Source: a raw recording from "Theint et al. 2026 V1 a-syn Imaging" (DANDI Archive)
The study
The authors inject primary visual cortex (V1) of Thy1-jRGECO1a mice with alpha-synuclein pre-formed fibrils, which seed aggregates, or a control solution, and image awake mice through a cranial window over the following months, to study how this pathology affects spontaneous and visually evoked activity.

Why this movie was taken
It is one of many recordings, across mice, months and viewing conditions; nobody chose it for what it shows. It was made 5 months after injection in an awake, head-fixed mouse, in upper layers of V1; whether fibrils or control were injected is not stated. jRGECO1a is a red calcium indicator that brightens in neurons and their processes when they fire; it does not report aggregates. Left: fluorescence. Right: the same field as dF/F against each pixel's 30th percentile, black 0% to white +66%; faint flickering grain is photon noise. By protocol, gratings drifting in one of 8 directions were shown to the opposite eye for 1 s, with 3 s of gray between; onsets and directions are unknown. The clip is a 59.6 s excerpt, 150 frames, each averaging 4 raw frames (10 Hz), about 0.4 s apart; 1.1 µm per pixel. Frames are rigidly aligned; motion in depth remains, bleaching is uncorrected, and the view may be rotated or mirrored.

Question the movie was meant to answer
Which neurons or processes change in brightness while gratings are presented, when, how strongly, and how much together?

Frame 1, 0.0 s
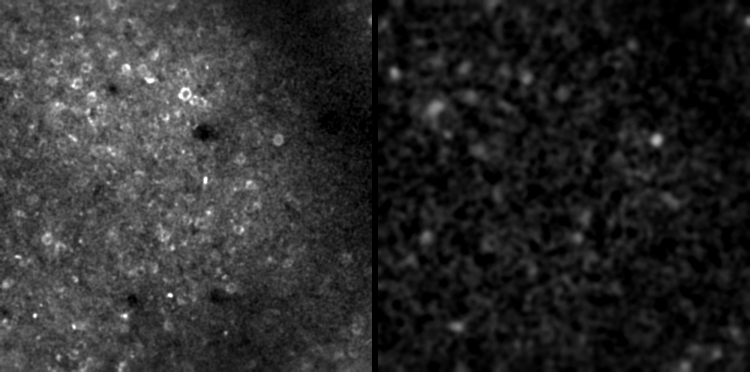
These are layer 2/3-like excitatory neurons of mouse V1, embedded in a neuropil of dendrites and axons. Thy1 drives jRGECO1a mostly in pyramidal cells, and the sensor carries a nuclear export signal, so many somata appear as rings. The small, very bright spots could be processes cut in cross-section or indicator accumulated in lysosomes, which this sensor is known to do (PMC4846379); brightness alone does not mean firing. Blood vessels probably make the dark round gaps, and a larger overlying vessel or the window edge may shade the dim side of the field.

When a neuron spikes, calcium enters through voltage-gated channels and the indicator brightens rapidly. In Thy1-jRGECO1a mice its signal then halves in only about 0.11-0.18 s (PMC6181368, anesthetized V1), so a soma that stops firing can lose most of its signal between two frames 0.4 s apart. Many mouse V1 cells prefer particular grating directions, so each stimulus should recruit a different sparse subset, while running or arousal could modulate many cells together. Seeded alpha-synuclein might alter this activity, but the treatment here is unknown.

At this moment the network is mostly quiet. A few scattered neurons sit modestly above baseline: most clearly an isolated soma bordering the shaded region, with a ring-shaped cell and a small cluster on the opposite side fainter. The neuropil shows no shared rise. One frame cannot tell whether these signals are rising, decaying, evoked or spontaneous.

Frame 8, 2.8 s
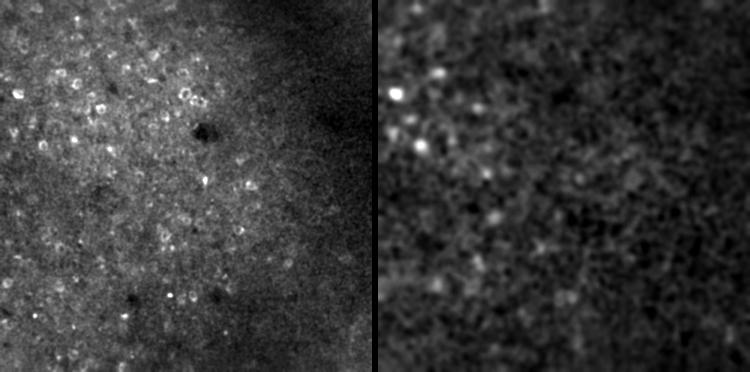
The network moves from sparse, scattered firing to two brief collective responses. Single neurons brighten and fade until 0.8 s. At 1.2 s the neuropil rises by about 8%, and the large ring-shaped cell, a soma beneath it and several somata far from the shaded region brighten together, most fading by 2.0 s. The isolated soma beside the shade fires repeatedly, at 0.4, 1.6 and 2.4 s. Between 2.4 and 2.8 s a cluster of somata far from the shade brightens together, two of them strongly, and the neuropil lifts to about 10% above baseline.

A grating onset could do this: shared feedforward and recurrent input would raise calcium across the neuropil's many processes, while only the somata driven past threshold brighten strongly. Arousal or running could also do so.

The isolated soma loses most of its signal in the same step. This indicator clears fast enough in these mice for a neuron that simply stops spiking to do that within one frame, so the cell may fall silent just as the cluster starts. Whether the two changes share a cause will need further repeats.

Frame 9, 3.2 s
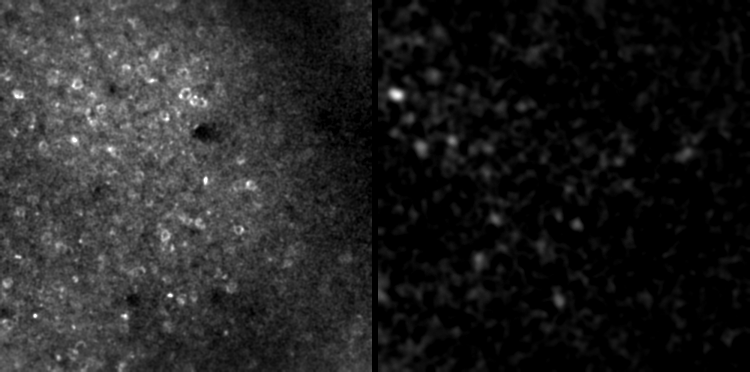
The collective rise is brief in the neuropil but outlasts it in the cells that led it. Within about 0.4 s the neuropil falls back to baseline and most weaker members of the cluster fade. One soma at the far edge of that cluster stays strongly bright, so it is probably still spiking, because calcium left from a single burst would have largely cleared by now. Its bright neighbour drops to about half, and a small filled source beside them is now raised too.

A grating that began between 2.4 and 2.8 s would still be on, so a response that is strongest at onset in the neuropil and continues in a few well-driven somata remains plausible. A brief arousal-linked input could also start this way. Most cells losing their signal within one frame is what this fast indicator should show when spiking stops, so it does not require the tissue to have moved out of focus.

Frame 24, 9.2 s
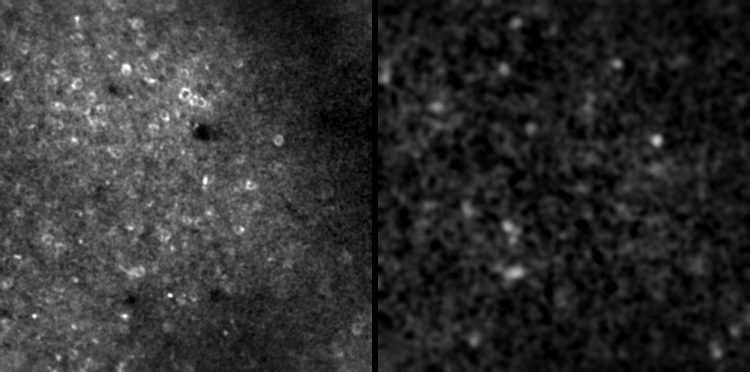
The network alternates between quiet spells and brief rises, with a partly different set of neurons active each time. The edge soma of the first cluster tapers through 3.6 s and is gone by 4.0 s, a response of about a second. Somata and neuropil are quiet at 4.8-5.2 s. From 5.6 to 6.4 s the neuropil lifts by about 6%, the isolated soma and a cell pair in the lower neuropil brighten, and the large ring-shaped cell follows modestly.

Between 6.4 and 6.8 s activity changes hands. A soma at the lower edge becomes the brightest and stays so through 7.6 s, and the small filled source that was raised at 3.2 s climbs beside it, while the isolated soma fades to baseline. This switch comes about 4 s after the one at 2.8 s and again lasts about a second, as two successive gratings of different direction would produce; two repeats are not yet proof.

The neuropil then sinks to its lowest level so far by 8.4 s. A rise at 9.2 s, with the isolated soma and the lower pair active again, falls between those two switch points, so it is probably spontaneous or arousal-linked.

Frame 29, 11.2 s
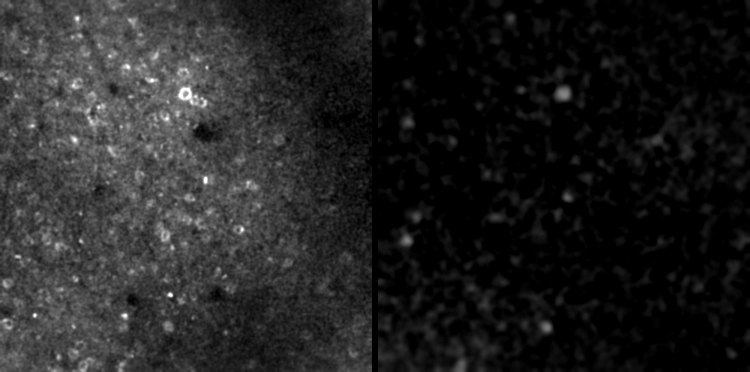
Neurons fire in a staggered sequence, then activity switches to a new set. The isolated soma beside the shaded region gives the most convincing sustained spiking so far: it stays bright from 9.2 s, peaks near 10.4 s, then falls by half at 10.8 s and nearly to baseline by 11.2-11.6 s. That is slower than the indicator alone would clear, so its spiking probably tapers off. A mid-field soma flares beside it at 10.4 s and is silent by 10.8 s, as expected after a brief burst.

At 10.8 s two somata near the edge far from the shade and one in mid-field brighten together. One edge cell drops out at once; the other and the mid-field cell persist weakly at 11.2 s. This switch follows those at 2.8 and 6.8 s by multiples of 4 s, and once more the isolated soma gives way as the new cells start. The spacing makes a grating response more likely, with a third direction recruiting a third set of cells.

The neuropil falls to baseline by 11.2 s, when the large ring-shaped cell brightens alone, probably from its own firing.

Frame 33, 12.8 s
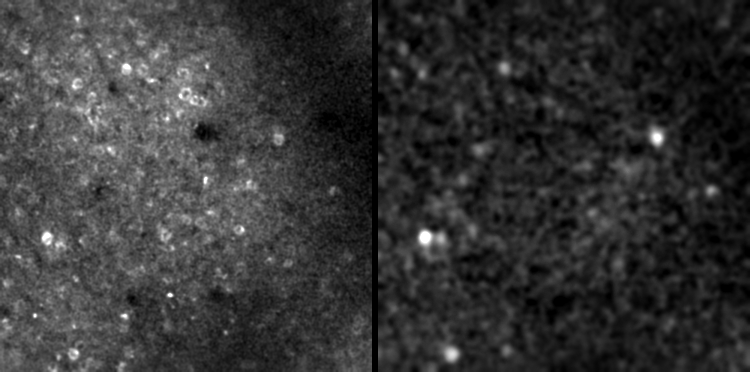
The network moves from staggered firing by single cells toward a broader rise in which several neurons are active together. The large ring-shaped cell fades over about 0.8 s from 11.2 s, slower than the indicator clears, so its spiking probably tapers. Two adjacent mid-field somata are bright at 12.0 s and silent by 12.4 s, as brief firing would produce. At 12.0 s a small neighbour of the isolated soma is also bright; the isolated soma itself is still quiet.

The strongest response then comes from a soma on the side away from the shade. It jumps up by 12.4 s, while the neuropil is still low, and remains at the top of the display at 12.8 s, so it is probably still spiking. The isolated soma starts at 12.4 s and is stronger at 12.8 s. At 12.8 s the neuropil lifts by about 8% and other scattered somata join.

This rise begins in the second half of the interval between the recurring switch points at 2.8, 6.8 and 10.8 s, so arousal, spontaneous activity or a delayed recovery after a stimulus suits it better than a new grating onset.

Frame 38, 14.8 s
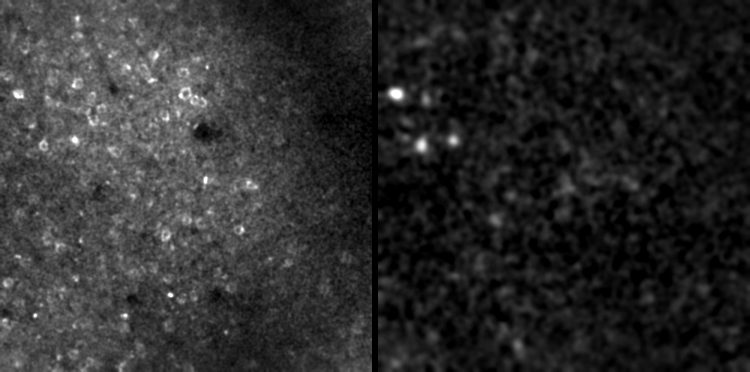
The shared rise settles into a lasting, moderate one, while activity passes between small groups of neurons. The neuropil eases from about 8% at 12.8 s to 5-6% and stays there through 14.8 s. The strongest soma keeps under half its signal at 13.2 s, as calcium clearance after a burst would leave. The isolated soma instead stays high to 14.0 s and fades by 14.8 s, so it keeps spiking before tapering off.

A second group builds in steps: a soma within the shade brightens at 13.6 s, then by 14.0 s the large ring-shaped cell, two mid-field somata and one far from the shade join. The mid-field pair is still raised at 14.4 s and nearly gone by 14.8 s.

At 14.8 s three neighbouring cells far from the shade are bright. Two of them, the edge soma and its neighbour, are the pair that led at 2.8 s, exactly three 4 s cycles earlier; the third, the small filled source, has climbed since 14.0 s. Switches at 2.8, 6.8, 10.8 and now 14.8 s fit the stimulus cycle, and the return of the same pair fits a repeated preferred grating direction better than refocusing or chance.

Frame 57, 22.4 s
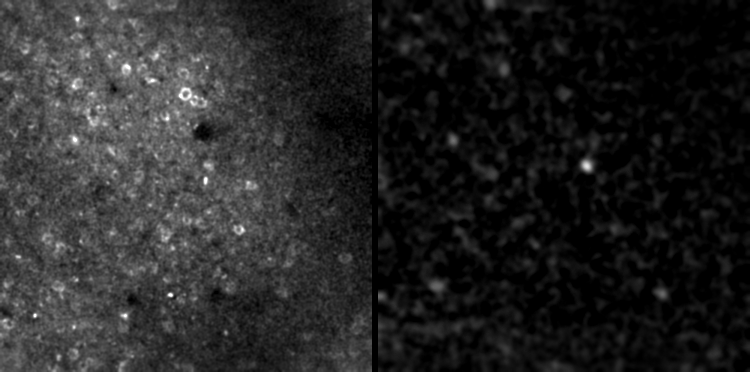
Activity keeps turning over on top of a raised neuropil that lasts until 18.8 s. The three-cell group stays on through 15.2 s, its edge soma until 15.6 s, and all are quiet by 16.0 s, a response of about a second. A soma in the lower shade then fires strongly at 16.4-16.8 s. The neuropil varies between about 3 and 7% with no sharp onset, which suits slowly varying shared or arousal-linked input.

At 18.8 s another set switches on: the lower-edge soma with the small filled source, as at 6.8-7.6 s three cycles earlier, now joined by a soma beside the lower vessel gap and two others. They fade over about a second as the neuropil falls. A repeat at this spacing again points to a direction-tuned grating response.

Other firing does not follow that cycle closely. The isolated soma is active at 17.2-18.4 s and again at 20.8-21.2 s, the large ring-shaped cell peaks strongly at 20.4 s with several somata far from the shade, and an edge soma fires at 16.0 and 21.2 s. Somata and neuropil then go almost silent at 21.6 s, before one soma below the vessel gap fires against quiet neuropil at 22.4 s.

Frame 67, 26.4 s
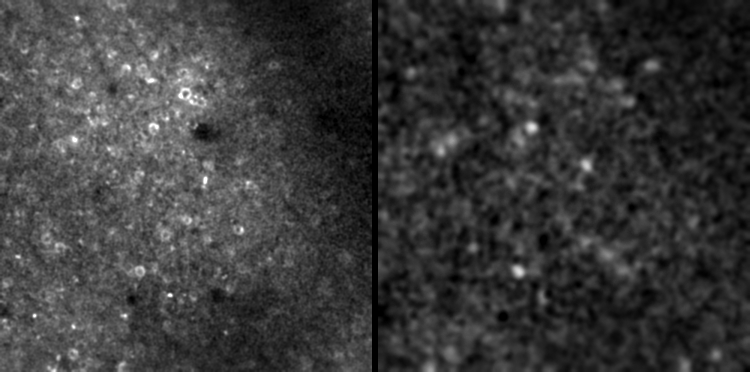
The network gives a weak response, goes through over a second of near silence, then enters one of its broader calcium rises. At 22.8 s the neuropil lifts and the edge soma's neighbour and the small filled source brighten modestly, at the next point of the 4 s cycle. The soma below the vessel gap has lost its signal by then. From 23.2 to 24.8 s neuropil and most somata stay low, apart from one lower soma firing at 24.0 s.

At 25.2 s three widely separated somata brighten with a weak neuropil rise. The rings also smear in this frame, so the brain is moving and these amplitudes are uncertain. They have largely faded by 25.6 s, when a different mid-field soma is bright.

By 26.4 s the neuropil is about 10% above baseline across the field, even into the shade, and several scattered somata stand out, including the one below the vessel gap again. A surge of arousal could depolarise many cells together, and the movement just before would fit an aroused animal. However, some rings in the lower field have only now become crisp, so a shift in depth probably contributes to the soma signals in this stretch.

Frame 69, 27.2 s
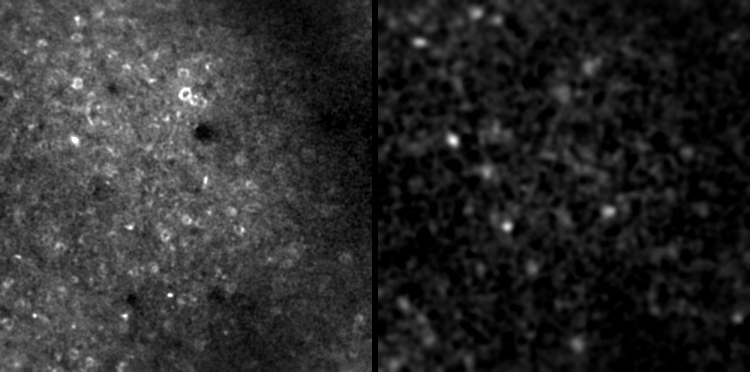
The network's broadest calcium rise so far ends within about a second, as one stimulus-locked cell takes over. The neuropil is still about 10% above baseline at 26.8 s, evenly across the field, and falls to about 4% by 27.2 s. A rise that began by 26.0 s and builds over three frames suits arousal or slowly recruited shared input, though tissue movement in this stretch may add to it.

Most somata that stood out at 26.4 s are gone by 26.8 s. A cell that stops spiking can lose its signal that fast with this indicator, and some rings also soften, so firing and focus cannot be separated for each of them.

The small filled source far from the shade jumps at 26.8 s and stays strong at 27.2 s as the neuropil falls. It was bright at 2.8-3.2, 7.2, 10.8, 14.8, 18.8 and 22.8 s as well, so it is an active neuron or process that answers at nearly every point of the 4 s cycle, as a broadly tuned grating response would. Other small sources and rings appear only at 27.2 s, from new firing or refocusing.

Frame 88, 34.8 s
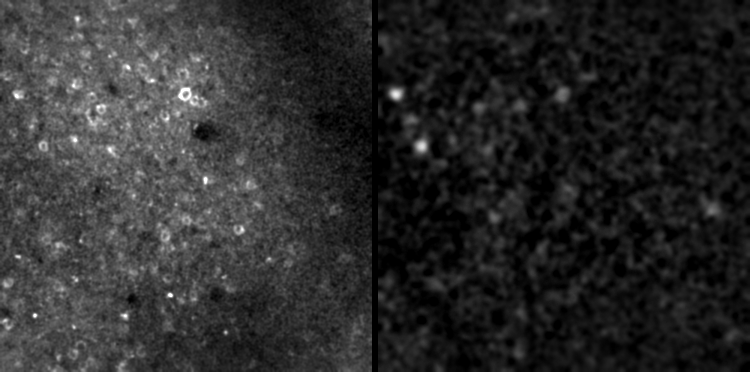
The network falls in and out of lulls, then re-engages with a shared rise and a familiar set of neurons. At 28.0-28.8 s the large ring-shaped cell is among the brightest, with a soma in the lower shade and several in mid-field, so it is probably firing repeatedly. By 29.2-29.6 s somata and neuropil are almost uniformly below baseline. Stable rings and spots keep nearly all their contrast, so lost light or focus explains little of this drop; shared input probably falls.

The lull is interrupted. A mid-field soma fires at 30.0 s, and at 30.8 s the soma beside the lower vessel gap and others at the lower edge switch on and persist to 31.2 s, at the expected point of the 4 s cycle. Silence returns at 32.0-32.4 s.

From 32.8 to 34.4 s the neuropil lifts by 5-8%; the isolated soma gives its strongest response so far at 33.2 s, an edge soma flares at 33.2-33.6 s and the large ring at 34.4 s. At 34.8 s the edge soma and its neighbour take over while these fade. They are the same pair that led at 2.8 and 14.8 s, a whole number of cycles earlier, which strongly favours a tuned grating response over chance.

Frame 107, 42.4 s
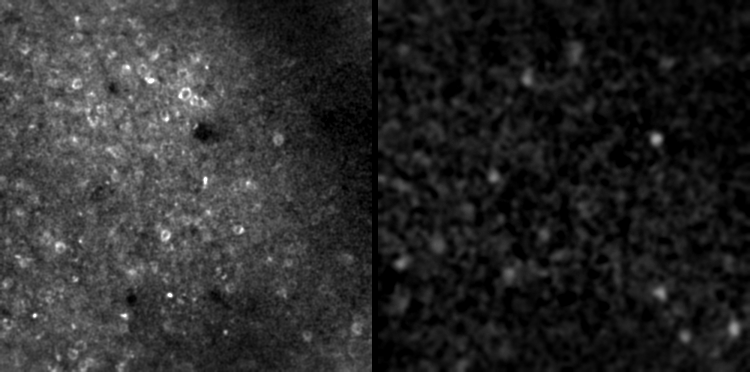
The network drops out of its shared rise, becomes broadly active twice, and goes nearly silent between. At 36.0-36.8 s one soma far from the shade is strongly bright against quiet neuropil, a sustained private burst that ends by 37.2 s. The large ring-shaped cell and scattered somata then brighten, and at 37.6 s two somata in the lower shade fire together, among the strongest signals here, while the neuropil rises to 7-9%.

At 38.8 s the lower-edge soma and the small filled source switch on together and stay bright to 39.6 s as the neuropil falls. This pair also led at 6.8-7.6 and 18.8 s, so it returns at the same phase of the 4 s cycle, as cells tuned to a repeated direction should.

At 39.6-40.8 s nearly everything, shade included, is below baseline. Rings and inert-looking spots keep almost all their contrast, so lost light can explain only a small part; a fall in neuropil calcium is likelier, perhaps with lower arousal. The isolated soma starts firing within this trough at 40.4 s.

By 41.2 s the large ring, the soma that burst at 36.0 s and the isolated soma are bright. The isolated soma fades and fires anew at 42.4 s, with others within the shade.

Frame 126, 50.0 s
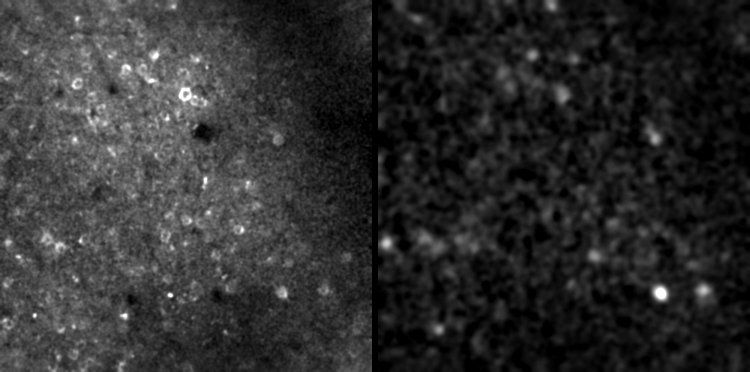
The network runs through two cycles of selective responses, a field-wide trough and a strong burst of mixed activity. At 42.8 s a soma near the far edge and one in mid-field brighten together; the same pair was active at 10.8 s, eight 4 s cycles earlier. A soma above the vessel gap fires alone at 44.0 s, and at 45.6 s the large ring-shaped cell and a mid-field soma are strong. At 44.8 s the lower field is dark while the upper field is slightly raised, so that dip is not field-wide.

At 46.8 s the edge soma far from the shade reaches the top of the display, with its neighbour and the small filled source weaker, as at 2.8, 14.8 and 34.8 s. It stays bright into the trough at 47.6-48.0 s. Stable structures keep their contrast there, so falling neuropil calcium explains the trough better than lost light.

At 48.8 s four separated somata, including a close neighbour of the isolated soma, are strongly bright over a raised neuropil. By 50.0 s they have faded and two lower-shade somata are brightest, with the large ring and the isolated soma also raised. These last two bursts fall between the tuned responses, so they are probably spontaneous or arousal-linked.

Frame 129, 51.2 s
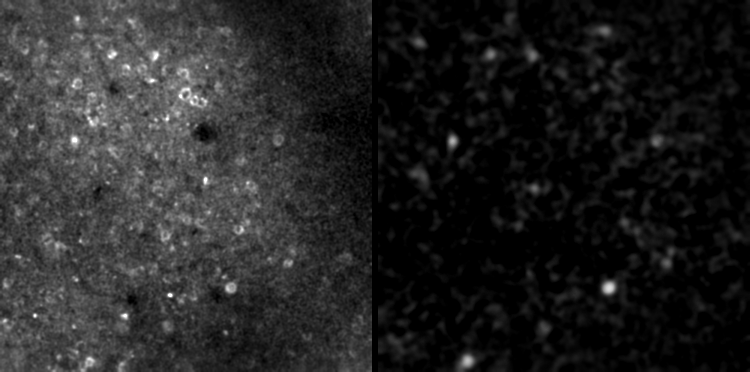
Activity passes from one set of neurons to another at the next stimulus point. The lower-shade soma that led at 50.0 s fades at 50.4 s and is gone by 50.8 s. The large ring and the isolated soma instead peak at 50.4 s, alongside a brief flare in an edge soma, so the outgoing group does not rise and fall together. The ring then drops to near baseline over two frames, which calcium clearance explains without a depth shift, since its outline stays crisp.

At 50.8 s widely separated somata take over: one beside the lower vessel gap, one at the edge below, the small filled source far from the shade, and a weaker one near the opposite edge. All persist at 51.2 s, the vessel-side cell somewhat weaker. These cells also switched on together at 18.8 s, eight cycles earlier, and some of them at 38.8 s. Distant cells that return as a set at the same phase are best explained by shared tuning to one grating direction, as mouse V1 preferences are largely intermixed in space.

The neuropil sinks meanwhile, from about 5 to 1%. It has often fallen just after such a switch, so this drop may be part of the stimulus response, or reflect waning arousal.

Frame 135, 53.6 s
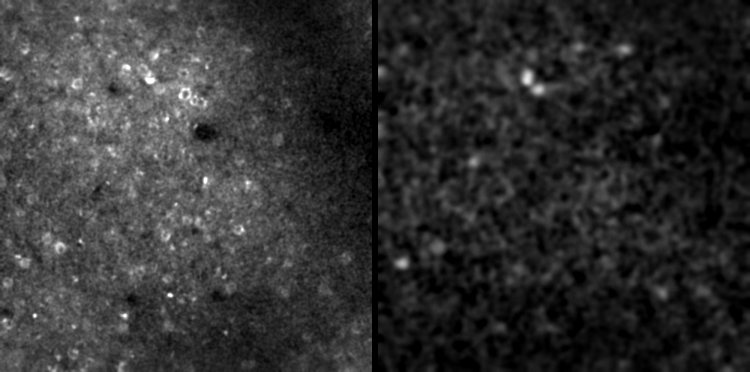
The network passes through a field-wide trough, after which a few neurons fire separately before the neuropil lifts. At 51.6 s even the shade darkens while rings and compact spots keep their contrast, so a fall in neuropil calcium is likelier than lost light. The leading somata fade in the same step, about a second after they switched on, which matches the length of one grating and the indicator's fast clearance.

At 52.4 s the neuropil rises faintly and the small neighbour of the isolated soma fires. An edge soma far from the shade flares at 52.8 s, halves by 53.2 s and is nearly gone by 53.6 s, too slow for a single burst to clear, so a few later spikes probably follow. Lower along that edge, another soma climbs from 52.4 s, peaks at 53.2 s and remains raised, probably from repeated spikes whose calcium adds up.

At 53.6 s the neuropil lifts by about 7%, shade included, and two adjacent sources above the vessel gap brighten abruptly. This comes before the next expected stimulus point, so arousal or spontaneous activity is likelier than a grating onset.

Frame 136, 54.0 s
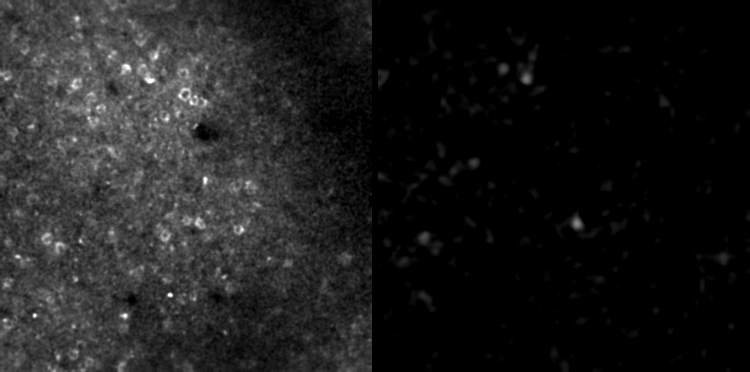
The neurons' shared rise at 53.6 s collapses, and only a few cells keep a signal of their own. Within 0.4 s the neuropil drops below baseline everywhere, shade included, while stable structures keep their contrast, so this looks like a real fall in diffuse calcium signal more than lost light. A rise this brief suits a short burst of shared input.

The two adjacent sources above the vessel gap separate: one stays raised but dimmer, so it is probably still spiking a little, while its partner is almost gone, which clearance alone can explain with this fast indicator. The edge soma that peaked at 53.2 s is now faint, and a soma on the side away from the shade stays weakly raised.

The brightest cell lies below the vessel gap. It has probably just fired: it stands out against falling neuropil, and the focus elsewhere has not clearly changed. One frame cannot show whether it will persist.

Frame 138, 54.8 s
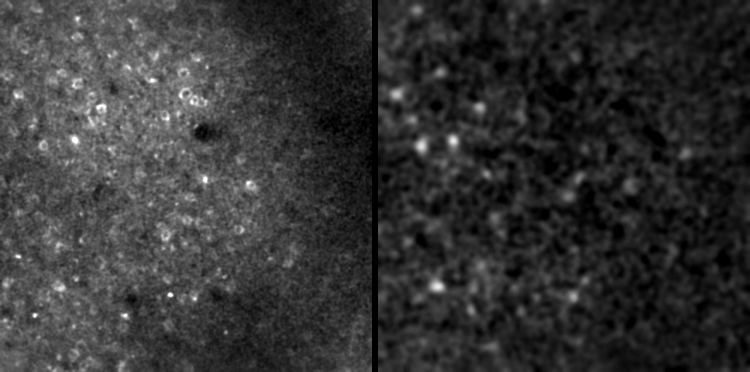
The network re-engages after the trough, and a familiar group of neurons switches on. The soma below the vessel gap has lost its signal by 54.4 s, as expected if it fired briefly at 54.0 s. At 54.4 s a lower soma far from the shade brightens while the neuropil is still low. It is stronger still at 54.8 s, so it probably fired repeatedly and its calcium added up; a weaker soma nearer the lower vessel gap joins.

At 54.8 s the neuropil lifts by about 8% across the field, and two neighbouring somata far from the shade brighten abruptly, with the edge soma beside them and several weaker cells. This is the group that led at 2.8 and 14.8 s and in part at 34.8 and 46.8 s, always a whole number of 4 s cycles earlier, so a grating of a preferred direction is the likeliest cause. Several of these cells have crisp outlines as they brighten, and a small shift in focus may add to the change, but focus alone would not return on the stimulus cycle.

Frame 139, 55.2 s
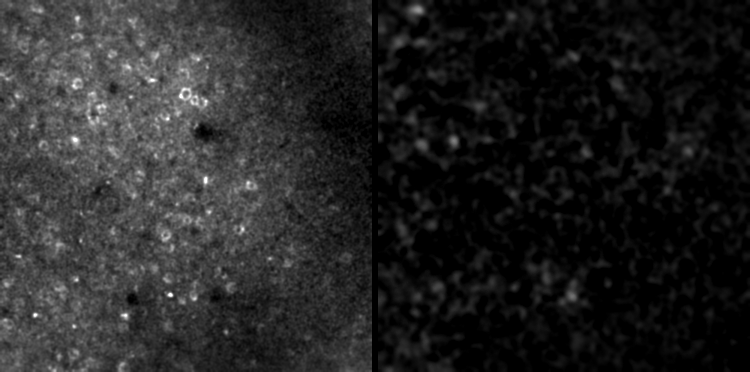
The network's broad rise collapses within 0.4 s, while the neurons that led it keep part of their signal. The neuropil falls from about 8% to near baseline across the field, as it often has just after a stimulus-locked switch, so a brief onset response followed by weaker or suppressed input is a plausible reading. The large ring stays crisp; compact spots stretch slightly, so brain movement may contribute a little.

The neighbouring pair far from the shade dims together to roughly half but still stands out. A cell that had stopped firing would have lost more, so both are probably still spiking, which makes their shared drive more convincing. The weaker soma near the lower vessel gap holds most of its signal, so it too is probably still active.

The lower soma that had built since 54.4 s is nearly gone, which means only that it stopped spiking, since calcium clears within a frame. An edge soma at the far corner brightens against the general fall, making it the best candidate for new firing.

